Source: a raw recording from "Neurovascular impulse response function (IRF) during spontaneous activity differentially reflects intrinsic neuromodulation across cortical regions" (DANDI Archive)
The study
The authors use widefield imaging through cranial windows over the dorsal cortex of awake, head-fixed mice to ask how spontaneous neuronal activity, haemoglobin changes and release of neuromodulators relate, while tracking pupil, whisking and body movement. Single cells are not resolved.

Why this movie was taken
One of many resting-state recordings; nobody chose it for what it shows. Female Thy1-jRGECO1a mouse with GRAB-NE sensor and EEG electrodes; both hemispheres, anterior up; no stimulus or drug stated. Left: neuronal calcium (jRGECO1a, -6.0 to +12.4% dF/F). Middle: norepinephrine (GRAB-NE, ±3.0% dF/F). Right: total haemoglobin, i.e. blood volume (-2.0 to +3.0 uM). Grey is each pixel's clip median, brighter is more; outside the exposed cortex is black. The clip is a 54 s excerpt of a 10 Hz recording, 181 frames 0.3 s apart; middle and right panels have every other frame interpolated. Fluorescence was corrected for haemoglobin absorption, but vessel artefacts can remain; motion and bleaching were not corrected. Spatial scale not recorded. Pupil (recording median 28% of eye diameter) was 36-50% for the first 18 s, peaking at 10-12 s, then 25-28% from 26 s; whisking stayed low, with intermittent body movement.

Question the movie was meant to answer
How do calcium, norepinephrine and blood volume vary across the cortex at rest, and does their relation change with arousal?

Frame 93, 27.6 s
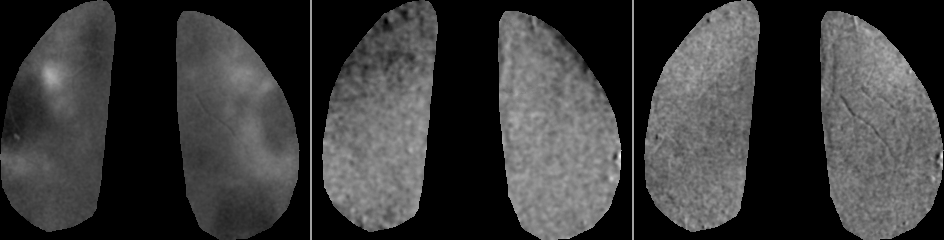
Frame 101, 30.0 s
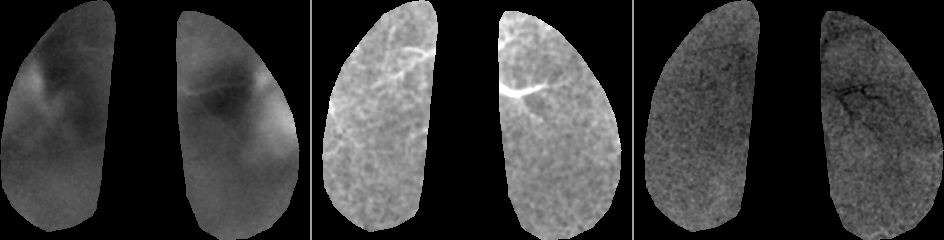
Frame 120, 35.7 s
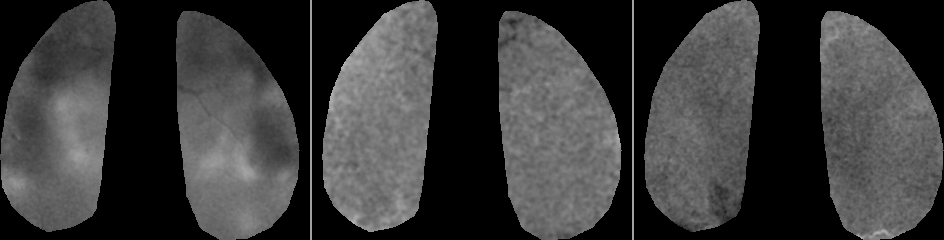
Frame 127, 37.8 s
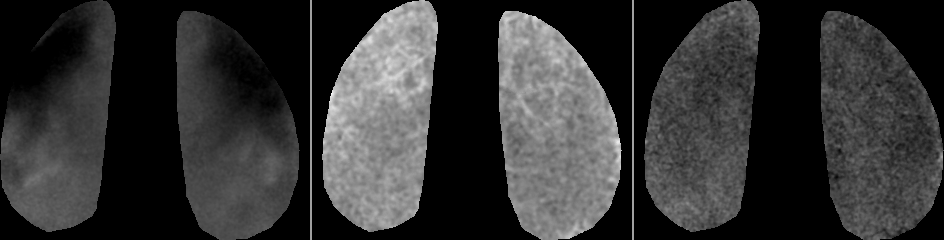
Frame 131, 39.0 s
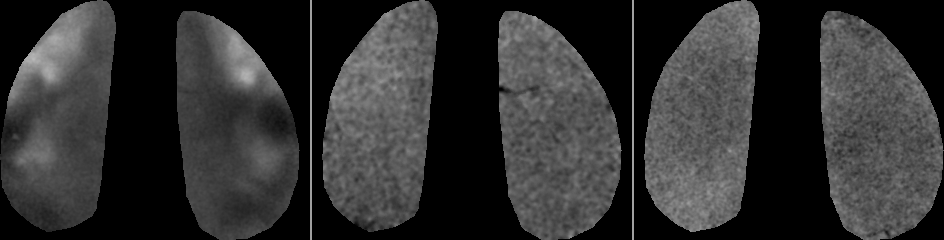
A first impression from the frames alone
Anterolateral lulls return about every 3.3-3.6 s while the pupil is small. Seen (frames and earlier notes): anterolateral calcium is lowest at about 30.9-31.2, 34.5, 37.8 and 41.1-41.4 s, so successive lulls are evenly spaced. The strong paired burst at 39.0-39.9 s falls between two of them. A second dip at 38.4 s breaks strict regularity, and lulls are less regular afterward. Inference: anterolateral cortex may enter a slow up/down-like cycle of about 0.3 Hz at low arousal, too fast for ordinary 0.1 Hz vasomotion. With four cycles, chance is a real alternative, as is entrainment to periodic body movement.

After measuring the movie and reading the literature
Quiet spells in frontal cortex, no proven rhythm
The front-side cortex on both sides of an awake mouse's brain went quiet together four times about 3.3 seconds apart, but the same quiet spells come at irregular times in all four other calcium recordings checked, so there is no good evidence of a clock-like rhythm.

The tests that would settle this rhythm - the whole recording's spectrum at 10 Hz and its coherence with EEG, breathing and movement - could not be run on the files given. Those that could be run mostly came out against it.

In this awake mouse, anterolateral calcium in both hemispheres dropped together at 30.9, 34.5, 37.8 and about 41 s, to 4.4-5.4% below the pixel median. The lulls are real: bilateral (r=0.84), with a distinct anterolateral outline, and without unusual vessel contrast. Two of the four last a single sampled frame. What causes them is untested.

The even spacing depends on choosing the deepest dips. Others of similar depth fall between, and a looser threshold gives seven lulls with interval CV 0.45 rather than 0.07. Power near 0.31 Hz exceeds AR(1) noise at p about 0.03, but not once any frequency is allowed (p=0.25-0.32). Autocorrelation near 3.3 s is zero in the broad region. In favour of a rhythm, a more lateral region gives autocorrelation 0.29 (p=0.002, uncorrected) and interval CV near 0.2, and spacing of the deepest four is rare in surrogates (P about 0.01), though that test was picked after seeing it. Some even run of four moderate dips appears in 60-67% of surrogates.

Other recordings weigh more. Of four other calcium movies (two of this mouse, two of other mice), none shows a 0.3 Hz anterolateral excess, and 0 of 31 runs of four lulls are as even as this one. The same lull map recurs in both other movies of this mouse, at irregular times. In fairness, an injected rhythm half as strong as the ongoing fluctuations was mostly missed, so a weak or brief cycle is not excluded.

The link with a small pupil is also weak. Raw values below -3% occur in 12 of 101 small-pupil frames and 0 of 80 others, but removing a slow baseline leaves 11 and 8, and in a second movie of this mouse the difference reverses.

Processing could contribute. Keeping one frame in three could fold 3.0 or 3.6 Hz activity or breathing to 0.3 Hz; this is untested. Subtracting a clip-wide median mixes lulls with arousal baselines. The nearest paper opened reports 3-6 Hz fluctuations that grow as the pupil shrinks (PMC7758730); bilateral ongoing activity is known (PMC6510533). The record does not mention the rhythm, and the paper was not found.

My reading: irregular bilateral lulls that happened to be evenly spaced four times in one clip.

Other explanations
1. A true, short-lived 0.3 Hz cycle (about 7%). For: band excess and lateral autocorrelation, both uncorrected. Against: four cycles, intervening dips, 0 of 4 other movies, any-frequency p=0.25-0.32.
2. Aliasing from excerpting: every third 10 Hz frame kept (3.33 Hz), so activity or breathing at about 3.0 or 3.6 Hz would appear at 0.3 Hz (about 11%; untested, needs the 10 Hz data). For: lag-one correlation is only 0.3-0.4; two lulls are single frames; 3-6 Hz power is larger at small pupil (PMC7758730). Against: two lulls last 2-4 frames.
3. Entrainment to body movement (about 3%). Not properly testable: only 2 s means exist. The bins at the lulls are 1.1, 3.0, 3.9, 1.0, with no consistent phase; 2 s correlation at 26-52 s is +0.41, n=13.
4. Haemodynamic or motion artefact (about 1%). For: haemoglobin in the same region has a band fraction of 0.39, and xcorr with calcium reaches 0.33; NE-sensor fraction is 0.29. Half of both channels' frames are interpolated, which smooths them. Against: calcium changes of 4-6% in one 0.3 s step are too fast for blood volume (inference), and motion proxy is normal in lull frames.

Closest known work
Nearest opened: PMC7758730 (passages read), widefield calcium in awake mice; 3-6 Hz fluctuations are larger when the pupil is smaller, with the engagement effect largest in somatomotor cortex. Same: state-dependent fluctuations in sensorimotor cortex. Differs: 3-6 Hz, largely global, during tasks. Left as new: only an unproven 0.3 Hz timing in one clip.
PMC6510533 (passages read): ongoing voltage and calcium activity in awake mice is largely bilateral. Same: left-right symmetry. Differs: no lull timing.
PMC5648115 (passages read): Thy1-GCaMP6 mice; a spectral peak near 1.5 Hz under anaesthesia is absent awake. Differs: no 0.3 Hz anterolateral rhythm in the passages read.
PMC4686423 (not opened, abstract): local thalamic reticular activation evokes spatially restricted slow waves. Differs: evoked.
PMC12632314 (not opened, abstract): ON/OFF periods induced in awake mice, including over sensorimotor cortex. Differs: optogenetically induced.

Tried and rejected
Spectrum, autocorrelation and interval tests against AR(1) and phase-randomised surrogates; the same spectral and autocorrelation tests against AR(1) surrogates, with any-frequency correction, in four other calcium movies; sliding windows and injected sinusoids as positive control; lull map as template in three same-mouse movies; lull-threshold sweep, all runs of four lulls, local-baseline pupil comparison and lull duration. My own claim that lulls are confined to small pupil was dropped: it does not survive local-baseline removal, and lull-map frames also occur at 30-33 s of rec_16137902, pupil 43-45 (30 and record). An NE-locked lull was dropped: GRAB at the lulls is 0.71, -0.14, 0.86, -0.83 %. Not possible here: 10 Hz spectrum, EEG delta, breathing or 10 Hz accelerometer coherence, uncorrected or isosbestic traces.

